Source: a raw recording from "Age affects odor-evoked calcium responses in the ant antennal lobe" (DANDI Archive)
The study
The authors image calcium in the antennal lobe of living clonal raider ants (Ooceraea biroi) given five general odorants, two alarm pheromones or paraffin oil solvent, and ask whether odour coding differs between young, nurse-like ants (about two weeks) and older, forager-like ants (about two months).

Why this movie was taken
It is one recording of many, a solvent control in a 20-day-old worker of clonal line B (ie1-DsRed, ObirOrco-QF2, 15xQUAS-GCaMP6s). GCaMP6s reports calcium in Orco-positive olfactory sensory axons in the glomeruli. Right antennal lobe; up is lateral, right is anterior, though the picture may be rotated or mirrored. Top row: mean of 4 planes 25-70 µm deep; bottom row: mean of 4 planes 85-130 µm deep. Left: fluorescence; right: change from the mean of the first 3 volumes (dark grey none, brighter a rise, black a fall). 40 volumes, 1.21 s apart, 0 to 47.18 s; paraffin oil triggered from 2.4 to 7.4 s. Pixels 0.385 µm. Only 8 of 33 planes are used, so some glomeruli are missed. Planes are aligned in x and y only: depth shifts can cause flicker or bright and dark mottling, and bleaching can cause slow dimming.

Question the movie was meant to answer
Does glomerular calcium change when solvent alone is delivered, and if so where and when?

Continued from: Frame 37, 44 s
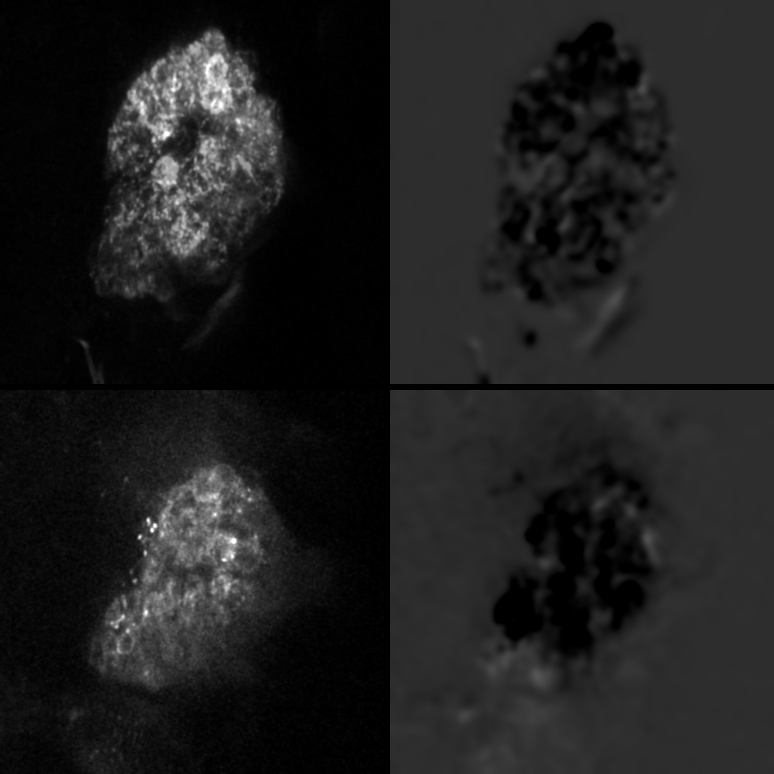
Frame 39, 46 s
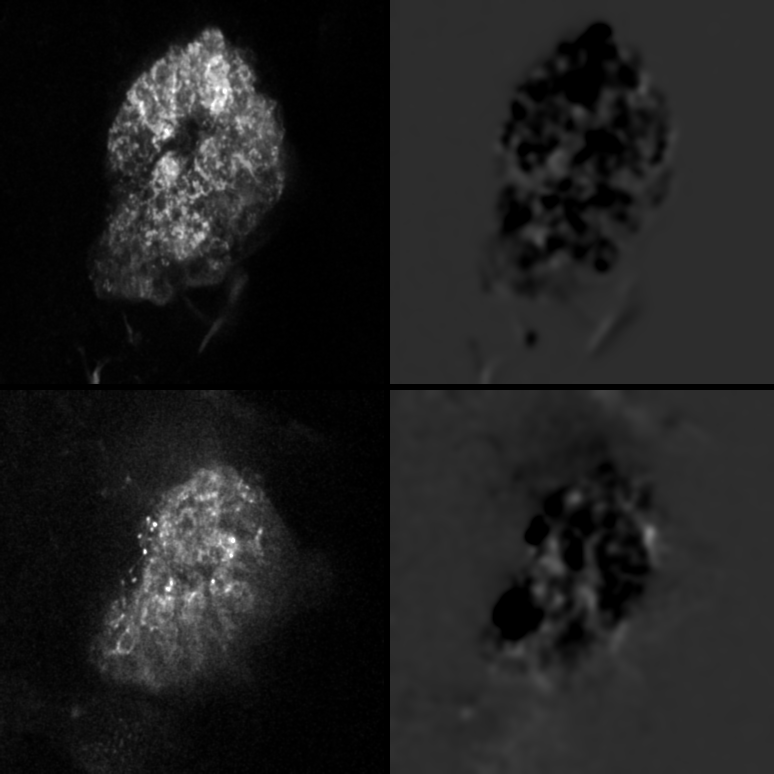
The antennal lobe shifts again about 38 s after solvent ended, exchanging which terminals lie in focus, and no glomerulus shows a rise that can be tied to solvent. Between 44 and 45 s, many deep central and posterior terminals return toward baseline and a few patches exceed it, while the medial rim and signal beyond it fade. This mix largely persists at 46 s. Central terminals regain more than half of their loss in about a second, so that part was focus rather than bleaching. The remainder, near 12 to 15% across the lobe, matches the slow dimming of other recordings and may well be bleaching.

Superficial terminals lighten at 45 s but dim again at 46 s, when a rounded central glomerulus loses part of its outline and a short process appears medial to the lobe. Planes within a volume are scanned in sequence, so one movement could reach the two depth ranges in different volumes.

The deep central patches might include spontaneous input, but they are irregular, and the brighter anterior strip still looks like a displaced border. The posterior-medial deficit persists.

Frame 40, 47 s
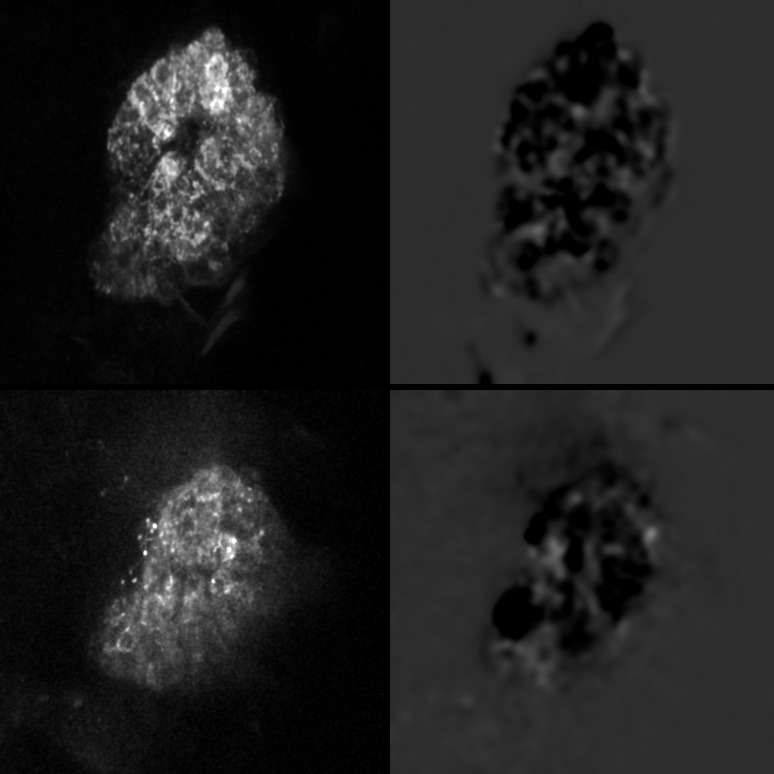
The antennal lobe ends the recording displaced, about 40 s after solvent stopped, and no glomerulus shows a rise in sensory input that can be tied to solvent. The last step is small within the superficial lobe, where glomeruli largely keep their outlines, but a process posterior-medial to it goes from above to below baseline and the long process beside its medial edge now appears as two segments. A slight change of focal position explains this; calcium would not redraw the processes.

In the deep lobe, the central posterior patches regroup and the posterior-medial rim brightens beside the unchanged deficit. The anterior strip contracts to a compact spot, again unlike a glomerulus filling with calcium.

Across the movie, the rises recur with displacement, are small puncta, or, like the deep lateral patch that peaked at 24 s, come too late to be tied to the solvent. So this ant gives no evidence that solvent alone drives these terminals, although its recordings with ethylpyrazine show that they can respond strongly. A weak response, inhibition or activity in unsampled glomeruli could still be hidden by the motion.

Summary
Orco-positive sensory axons carry odour information from the antenna to glomeruli. Receptor-driven spikes let calcium into their terminals, where GCaMP6s reports it as sensory input rather than lobe output. At 0 to 1 s the terminals were at rest, with patchy flicker and one deep posterior-medial glomerulus briefly above its mean. During delivery (2.4 to 7.4 s) no whole glomerulus clearly brightened. The superficial lateral tip fell at 4 s, small deep puncta rose by up to about 55%, and by 7 s deep central terminals had dimmed as the medial rim rose. The lobe rocked through depth throughout, with large changes near 19 and 24 s, while processes outside the lobe came and went. The deep posterior-medial deficit was already broad at 19 s and stayed low from 33 s, whereas many central terminals partly recovered at 45 s. A deep lateral spot appeared at 4 to 5 s and faded; terminals there formed an arc at 22 s, jumped to over 60% above baseline at 24 s, held near 40% or more to 30 s and faded by about 38 s. Lobe-wide signal fell by about 15%, much as in most other recordings, so that slow loss is probably largely bleaching; displacement explains the sharper local losses.

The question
The movie answers this largely in the negative. I saw no convincing solvent-evoked rise in any sampled glomerulus. The comparison that matters is ethylpyrazine in this same ant: despite similar movement, one deep glomerulus of about 70 µm² began to fill at 7 s, rose by about three quarters by 11 s and stayed bright to the end. With solvent, the rises at 4 to 13 s were puncta of under 20 µm², some already present before odour responses begin. The lateral patch at 24 s came about 17 s later than the ethylpyrazine onset. It may be terminals drifting into focus or spontaneous input, which I cannot separate. Another ant's solvent recording showed no sustained rise; a third was dominated by a displacement during its baseline. Terminal signal did fall locally, but the anatomy in focus changed too, so I cannot call these falls inhibition. A strong response in the sampled planes is unlikely. A weak one, like the roughly 35% rise in a small patch with ethanol in this ant, suppression, or activity in unsampled glomeruli remains possible.

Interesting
1. The lobe repeatedly revisits similar positions. It moved before the trigger as well as after, no more than usual at the trigger itself, and other recordings move about as much, so the solvent need not be the cause. Haemolymph pumping or feeding muscles could move the brain. I am confident of movement, but not of its cause. Faster imaging of a calcium-independent label with muscle recording would test this.

2. Some glomeruli are rings with dark cores, while a superficial central one looks filled. In honeybees, stained sensory axons were mainly restricted to the outer regions of glomeruli (PMC4148592), so rings may show similar layering. I am moderately sure for the rings. A filled glomerulus appears in a similar place in other recordings, including another ant's, so it may be a consistent type and not only a slice near a surface. Full-depth stacks with synaptic and projection-neuron labels would tell.

3. Discrete bright puncta line the deep posterior edge throughout, and also in this ant's odour recordings, though their arrangement shifts. They could be large axonal swellings, axon bundles in cross-section, or GCaMP aggregates. I am sure they recur, but not what they are. Odour stimulation and electron microscopy of the same region could distinguish these.

